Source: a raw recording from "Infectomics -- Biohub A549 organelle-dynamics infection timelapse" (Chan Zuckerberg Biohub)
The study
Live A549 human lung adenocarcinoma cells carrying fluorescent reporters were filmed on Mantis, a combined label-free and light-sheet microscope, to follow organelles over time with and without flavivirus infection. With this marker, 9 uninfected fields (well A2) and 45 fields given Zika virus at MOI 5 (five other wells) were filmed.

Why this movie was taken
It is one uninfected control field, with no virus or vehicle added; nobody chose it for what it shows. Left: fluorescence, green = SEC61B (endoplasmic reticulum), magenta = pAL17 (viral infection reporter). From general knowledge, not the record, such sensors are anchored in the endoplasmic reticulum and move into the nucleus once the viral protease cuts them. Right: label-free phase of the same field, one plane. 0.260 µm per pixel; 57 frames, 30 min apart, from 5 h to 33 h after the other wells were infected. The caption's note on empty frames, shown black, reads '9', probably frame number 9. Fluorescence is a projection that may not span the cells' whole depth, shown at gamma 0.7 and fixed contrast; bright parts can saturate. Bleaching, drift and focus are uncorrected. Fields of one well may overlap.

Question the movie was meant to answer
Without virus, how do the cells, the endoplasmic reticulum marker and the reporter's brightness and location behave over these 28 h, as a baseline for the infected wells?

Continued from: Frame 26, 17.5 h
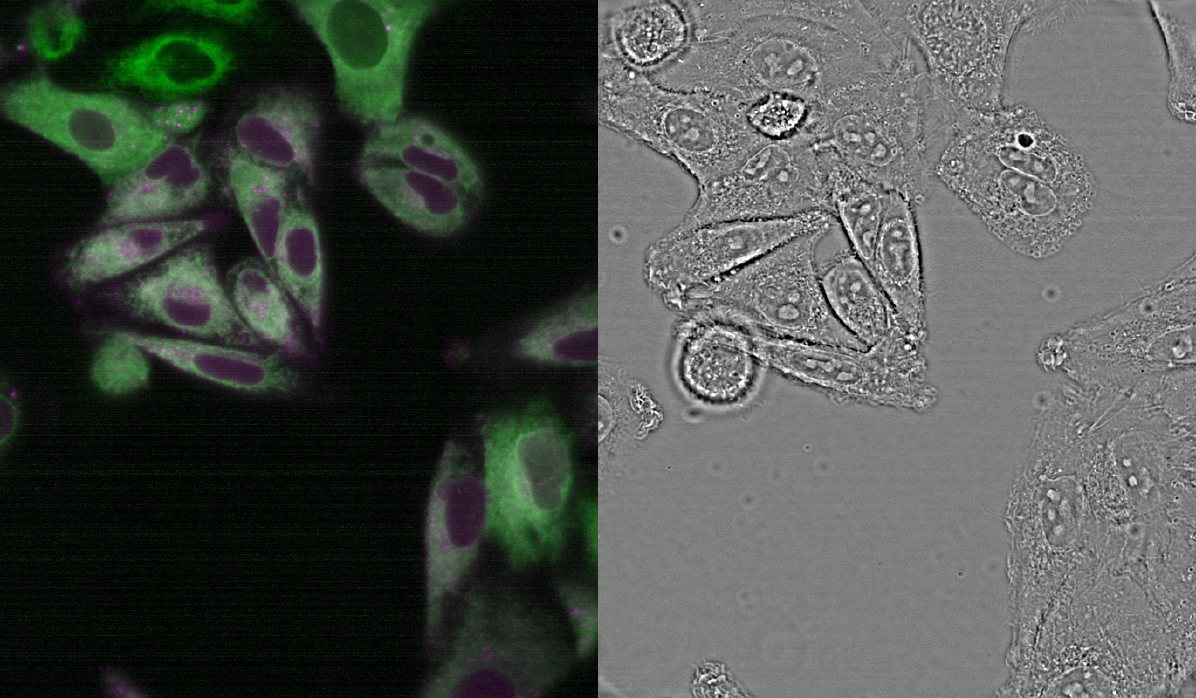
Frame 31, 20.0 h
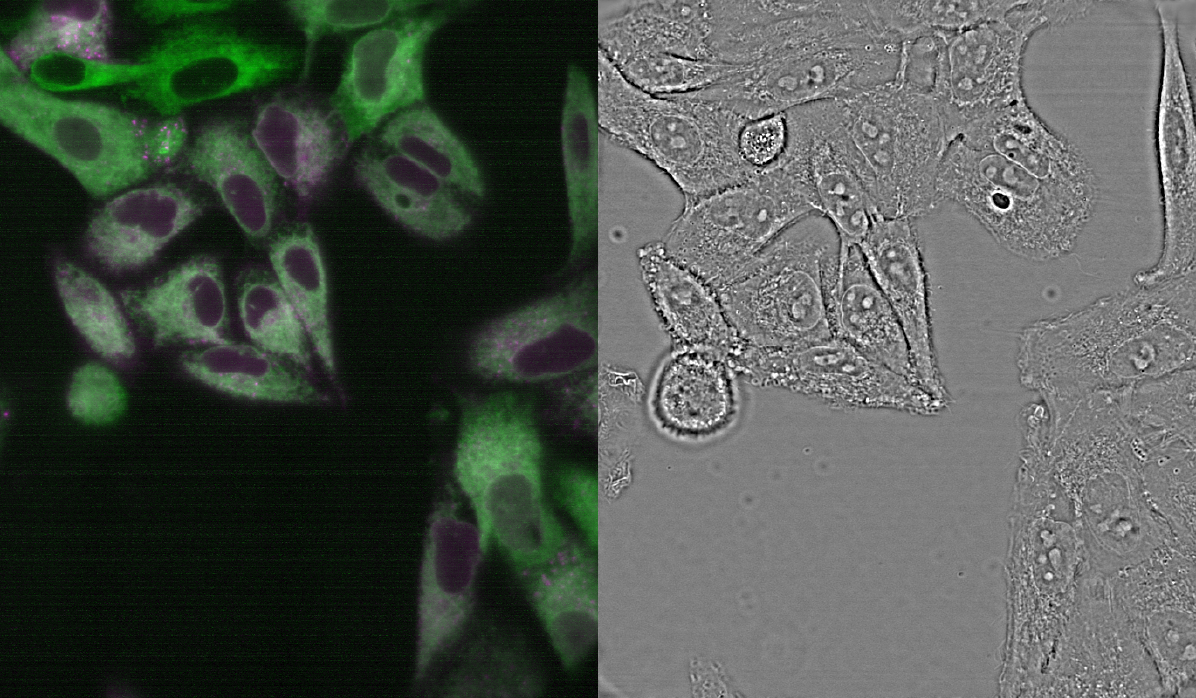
The SEC61B-rich cell in the right part of the upper group has completed the sixth clear division. Its nucleus was smooth at 17.5 h. By 18.0 h it was a narrow-waisted pair of lobes on retraction fibres, and by 18.5 h it was two daughters with re-formed nuclei, one still blebbing. The daughters' nuclei contain pAL17, but out-of-focus SEC61B over them makes it less obvious than in cells with less SEC61B. Contrast between the two markers is therefore a poor guide to how much reporter a nucleus holds.

The rounded SEC61B-rich cell at the group's edge probably divided too: a small, blebbing cell with a new nuclear rim was there at 18.5 h and had spread by 19.5 h. Its sister is not in view.

The multinucleate sphere has stayed undivided for at least 4.5 h. It keeps its SEC61B signal and does not fragment, consistent with prolonged mitotic arrest or detachment.

The central island cell nearly lost nuclear pAL17 contrast at 18.5 h without rounding and regained it by 19.0 h. Its left neighbour lost contrast by 20.0 h while phase still shows a nucleus, so nuclear position or tilt probably explains both.

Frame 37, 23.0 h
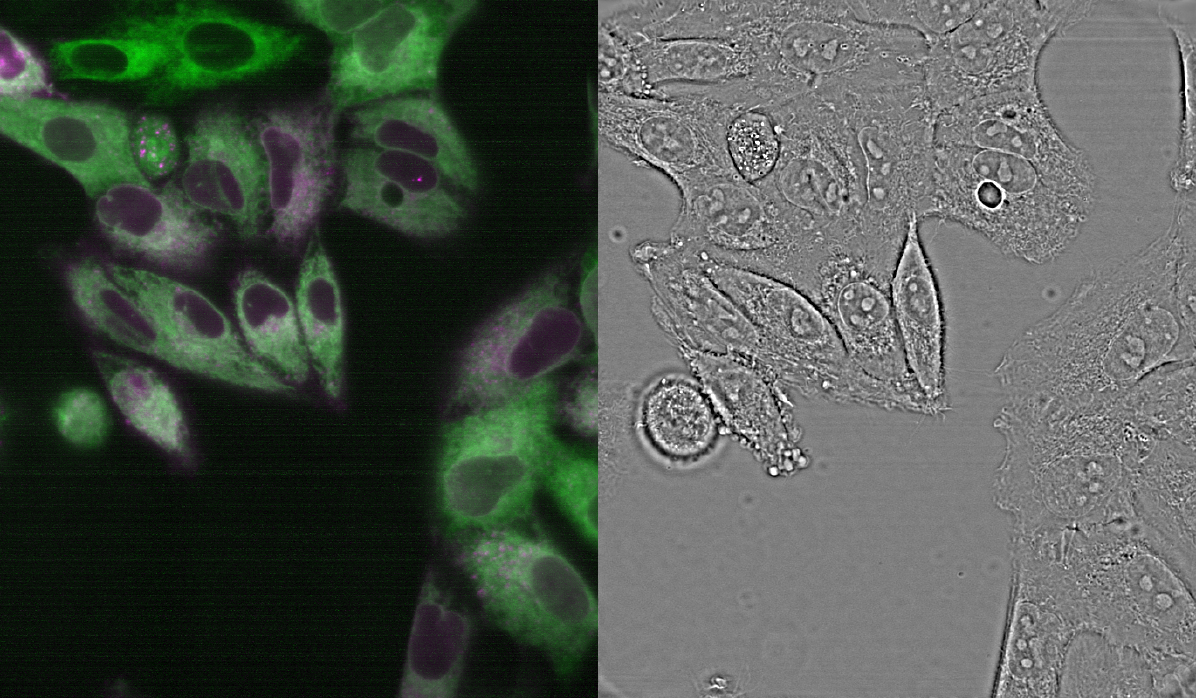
No new division is visible in these 3 h; the cells mainly rearrange. The island's lowest flat cell elongates and slides up between its neighbours to become the leftmost of the row, while the central cell, a daughter of the second division, spreads beneath the row in its place. By 23.0 h several lie nearly parallel, and the former left cell has been shifted outside them, beside the sphere. That cell regained a clear pAL17-positive nucleus by 20.5 h without dividing, supporting the tilt explanation. By 23.0 h it has narrowed again to a small nuclear patch with a blebby tip.

The multinucleate sphere has now stayed undivided for at least 7.5 h. Its intact outline and SEC61B signal argue against fragmentation, but cannot separate arrest from detachment.

A small granular cell in the upper group still carries the pAL17 puncta it has held since 5.0 h, now dimmer than before 12 h; lysosomes are a guess. It is the rounded cell that flattened early on. Nearby, one nucleus gains a sharp internal boundary from about 21.5 h, probably an envelope fold or overlapping ER. The right group extends lamellae into open substrate. A cell at the upper-left edge is especially rich in pAL17, again without virus.

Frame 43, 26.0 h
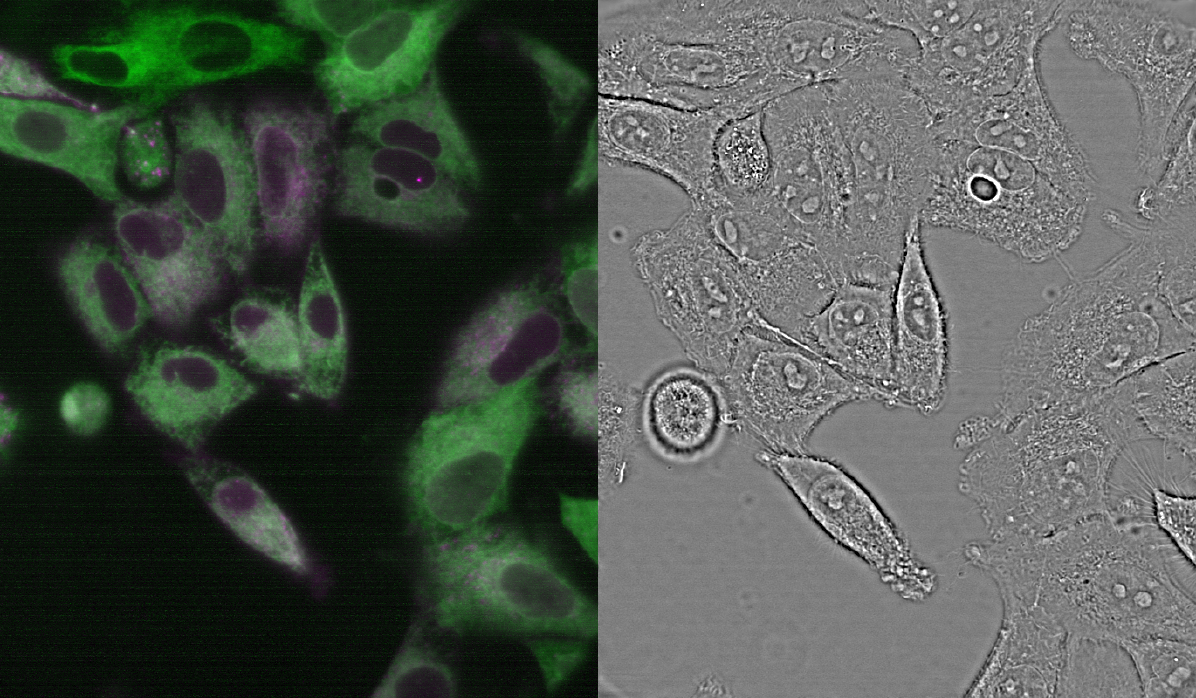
The former left island cell has broken away and is crawling into open substrate. It leads with its blebby tip, which holds pAL17 haze but almost no SEC61B, as expected if actin-driven protrusion outruns the ER and some pAL17 is not held in it. Its nucleus trails, and its pAL17-positive outline sharpened by 25.0 h without rounding or division. That again favours tilt or position as the cause of the earlier loss of contrast.

The multinucleate sphere, undivided for at least 10.5 h, is deteriorating. From about 23.5 h its SEC61B, even until then, collected into a dense mass on one side, and the cell shrank from about 16 to 14 µm across between 22.0 and 24.0 h. Collapsed or crowded ER in a failing cell fits this better than a stable arrest, though the nuclear state is not visible.

The second-division daughter that had spread beneath the row shortened, turned and spread toward the vacated area. SEC61B networks drew apart here by 26.0 h, yet phase shows thin lamellae and strands still bridging neighbours, so ER gaps overstate cell separation. The spiky ER margin of the cell with the notched nucleus probably reflects retraction from these contacts.

In the upper group, the sharp boundary inside one nucleus faded to a single smooth outline, favouring a transient fold or overlap. No new division is identifiable; other cells are entering from the right margin.

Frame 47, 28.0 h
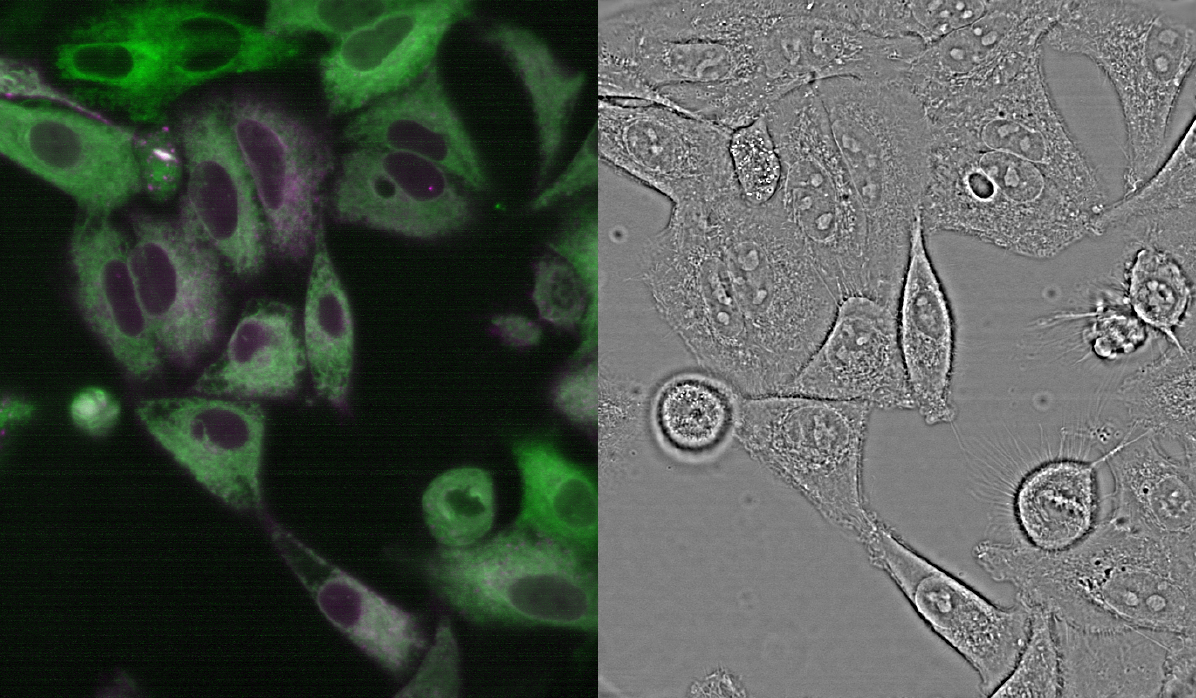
Two cells of the right-hand group have entered mitosis, showing steps mostly missed before. The upper one had a smooth, pAL17-positive nucleus at 27.0 h. By 27.5 h, while the cell was still elongated, SEC61B-marked membranes reached into a ragged zone that had lost pAL17, so the envelope had probably broken down before full rounding. By 28.0 h two unequal, blebbing bodies lay there on retraction fibres; division is likely, but their size difference leaves fragmentation possible until both respread with nuclei. Its SEC61B-rich neighbour kept an intact nucleus until 27.5 h, then became a sphere whose dark central gap matches a bar in phase, probably a metaphase plate excluding ER.

The multinucleate sphere, undivided for at least 12.5 h, still lacks such a gap and keeps its one-sided SEC61B mass. The migrating cell reached the lower right group and lost its blebby tip, perhaps because contact stopped protrusion, while a thin tail still tethers it to the island. A pAL17-rich cell at the edge of the upper group reached toward the granular cell with a thin process by 27.0 h. The bright bead now beside the granular cell appeared at the tip of that process, so it probably belongs to this neighbour and says little about the granular cell's health.

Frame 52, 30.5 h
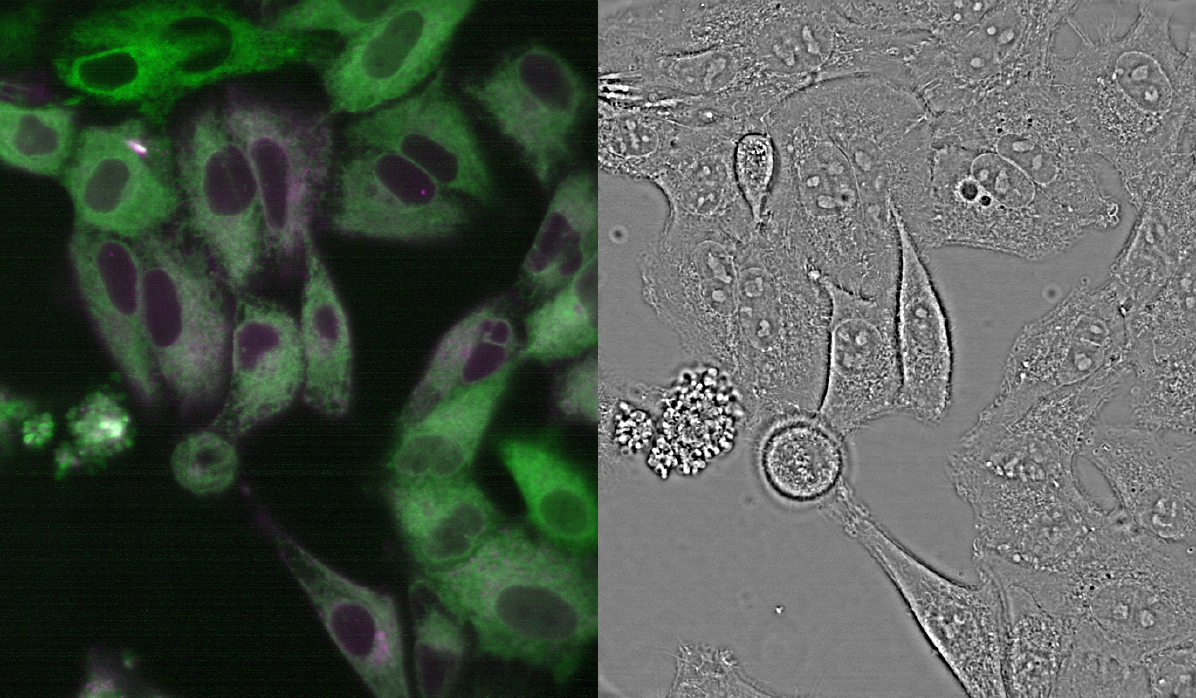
The multinucleate sphere has died, ending at least 13.5 h undivided. It was intact at 29.0 h, blebbing and breaking up by 29.5 h, and a cluster of membrane-bound bodies holding SEC61B and pAL17 by 30.0 h. This abrupt breakup fits apoptosis, after several hours of shrinkage and SEC61B clumping. Death after prolonged mitotic arrest is plausible, but no chromosome plate was ever seen, and in drug-arrested A549 cells fewer than 10% die in mitosis (PMC3006339). Slow failure after detachment or abnormal mitotic exit remains possible.

Three divisions bring the clear total to nine. The unequal bodies were true daughters, with pAL17-positive nuclei by 28.5 h. Their nuclei were mostly smooth at 29.0 h, yet SEC61B-lined clefts crossed them by 30.5 h, probably envelope folds formed after the envelope had closed. The metaphase cell split by 28.5 h and rebuilt nuclei by 29.0 h. A SEC61B-rich cell by the granular one lost its nuclear outline in phase at 28.5 h and was two blebbing daughters at 29.0 h.

The second-division daughter below the island contracted around an intact nucleus at 30.0 h, then rounded. Its ring-shaped ER gap without distinct nuclear pAL17 suggests early mitosis, perhaps a chromosome ring viewed end-on.

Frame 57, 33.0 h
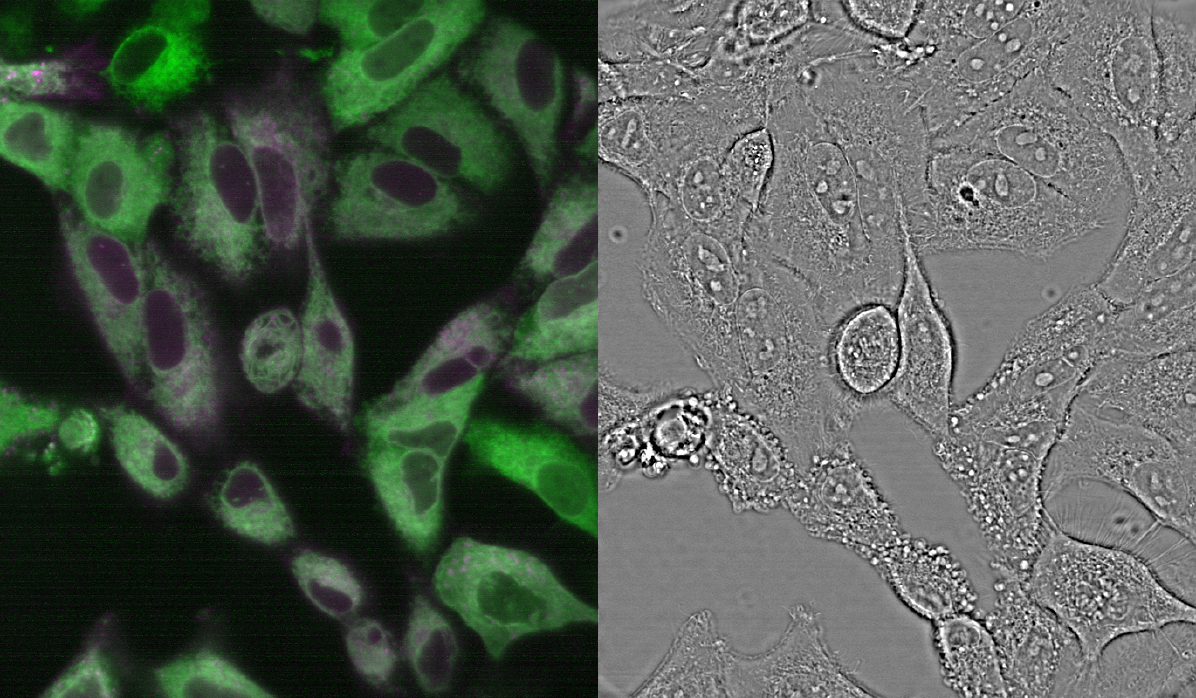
Two more cells divided, bringing the clear total to eleven, and two others are probably entering mitosis. The lowest island cell, a sphere with a ring-shaped ER gap at 30.5 h, had two daughters with pAL17-positive nuclei by 31.0 h, confirming mitosis. It was itself born in the second division at about 8.5 h, so one full cycle took about 22.5 h. The tailed migrating cell, probably its sister, rounded around an irregular ER-poor zone at 31.0 h, divided by 31.5 h and showed nuclear pAL17 again by 32.5 h. If so, the sisters stayed within about half an hour of each other despite very different paths. The four daughters now form a chain of contacts.

The island cell with the notched nucleus, a daughter of the third division, retained a shrunken nuclear pAL17 patch until 32.5 h, then rounded about 21 h after its birth, with SEC61B in curved strands around a central gap. The large lower-right cell went from a smooth nucleus to a ragged one as it withdrew along retraction fibres, suggesting envelope breakdown before full rounding.

A neighbour has reached the shrinking apoptotic remains; engulfment is possible but not shown. The bead beside the granular cell withdrew with the neighbour's process, and the granular cell persists. As a baseline, some nuclear pAL17 is normal and returns after mitosis, but it stays dimmer than the cytoplasm, so only nuclear enrichment should suggest infection.

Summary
These uninfected A549 cells kept growing, crawling and dividing while SEC61B traced the endoplasmic reticulum (ER) and nuclear envelope. Eleven divisions were clear, the first by 7.0 h and the last by 31.5 h, with none identified between about 18.5 and 27.5 h; two more were probable at the field edge (12.5–13.5 and 17.0–19.0 h). Well-resolved divisions took about an hour or less from rounding to daughters. At mitosis the envelope opened, the ER withdrew from the chromosomes, and the nuclear pAL17 pool dispersed, returning to daughter nuclei within about 30–60 min, probably by diffusion or re-import. One second-division daughter divided again after about 22.5 h, its probable sister after about 23 h, and a third-division daughter rounded after about 21 h, so the film spans about one cell cycle. Cell-covered area roughly doubled, from 31% to 61%. One multinucleate cell rounded at 15.5 h, shrank and clumped its SEC61B to one side from about 23.5 h, and broke up at 29.5–30.0 h, probably by apoptosis. At 33.0 h two further cells appeared to be entering mitosis.

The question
The movie answers location better than brightness. Without virus, most cells stay attached and cycle, and SEC61B keeps a reticular and perinuclear pattern apart from mitosis, rounding and death. Some pAL17 occupies nuclei throughout, leaves at mitosis and returns (8.0–8.5, 13.5–15.0 and 15.5–16.5 h), but it stays below the cytoplasm: nuclear to cytoplasmic ratio about 0.63 at 20–33 h, never above 0.84 in the nuclei measured. Two other uninfected fields gave medians of 0.56 and 0.66, whereas two Zika-treated fields gave about 2.0 and 3.3. Visible nuclear pAL17 therefore cannot score infection, but enrichment over the cytoplasm separates these fields well. Nuclear contrast can also drop briefly without division (18.5–19.0 h). Typical pAL17 brightness in cells halved by 20 h and then levelled off, in all three uninfected fields. SEC61B fell less overall and partly recovered here. Bright puncta became much rarer. Uncorrected bleaching makes brightness an unsafe readout without time-matched controls. The ratios come from displayed projections with automatic outlines that missed many nuclei, and repeated frames are not independent cells.

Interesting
1. The multinucleate cell's long rounding before death could be mitotic arrest caused by extra centrosomes. Rounding, SEC61B clumping and breakup are certain; arrest is only plausible, because no chromosome plate was seen and A549 cells rarely die in drug-induced arrest (PMC3006339). Labelled histones, tubulin and centrosomes, plus a caspase reporter, would distinguish arrest from detachment or failed exit.

2. A small part of pAL17 seems not to be held in the ER: it lies in nuclei and in ruffles and blebby tips that contain almost no SEC61B (5.0 and 25.0–27.0 h). Leakage, incomplete anchoring or host cleavage could each supply it. I am confident of the distribution and unsure of the cause. A mutant cleavage site, protein blots for a free fragment, and photobleaching of the nucleus would test it.

3. Several nuclei were lobed or crossed by SEC61B-lined clefts (13.5, 16.5–17.5 and 30.5 h). Some followed division directly, but one pair was mostly smooth at 29.0 h and clefted by 30.5 h, and a right-hand cell's nucleus became lobed at about 10–12 h with no division seen. Folding can therefore arise after the envelope has closed, perhaps as cells respread; overlap or micronuclei are alternatives. Three-dimensional imaging with lamin and DNA labels, in cells with and without SEC61B overexpression, would test it.

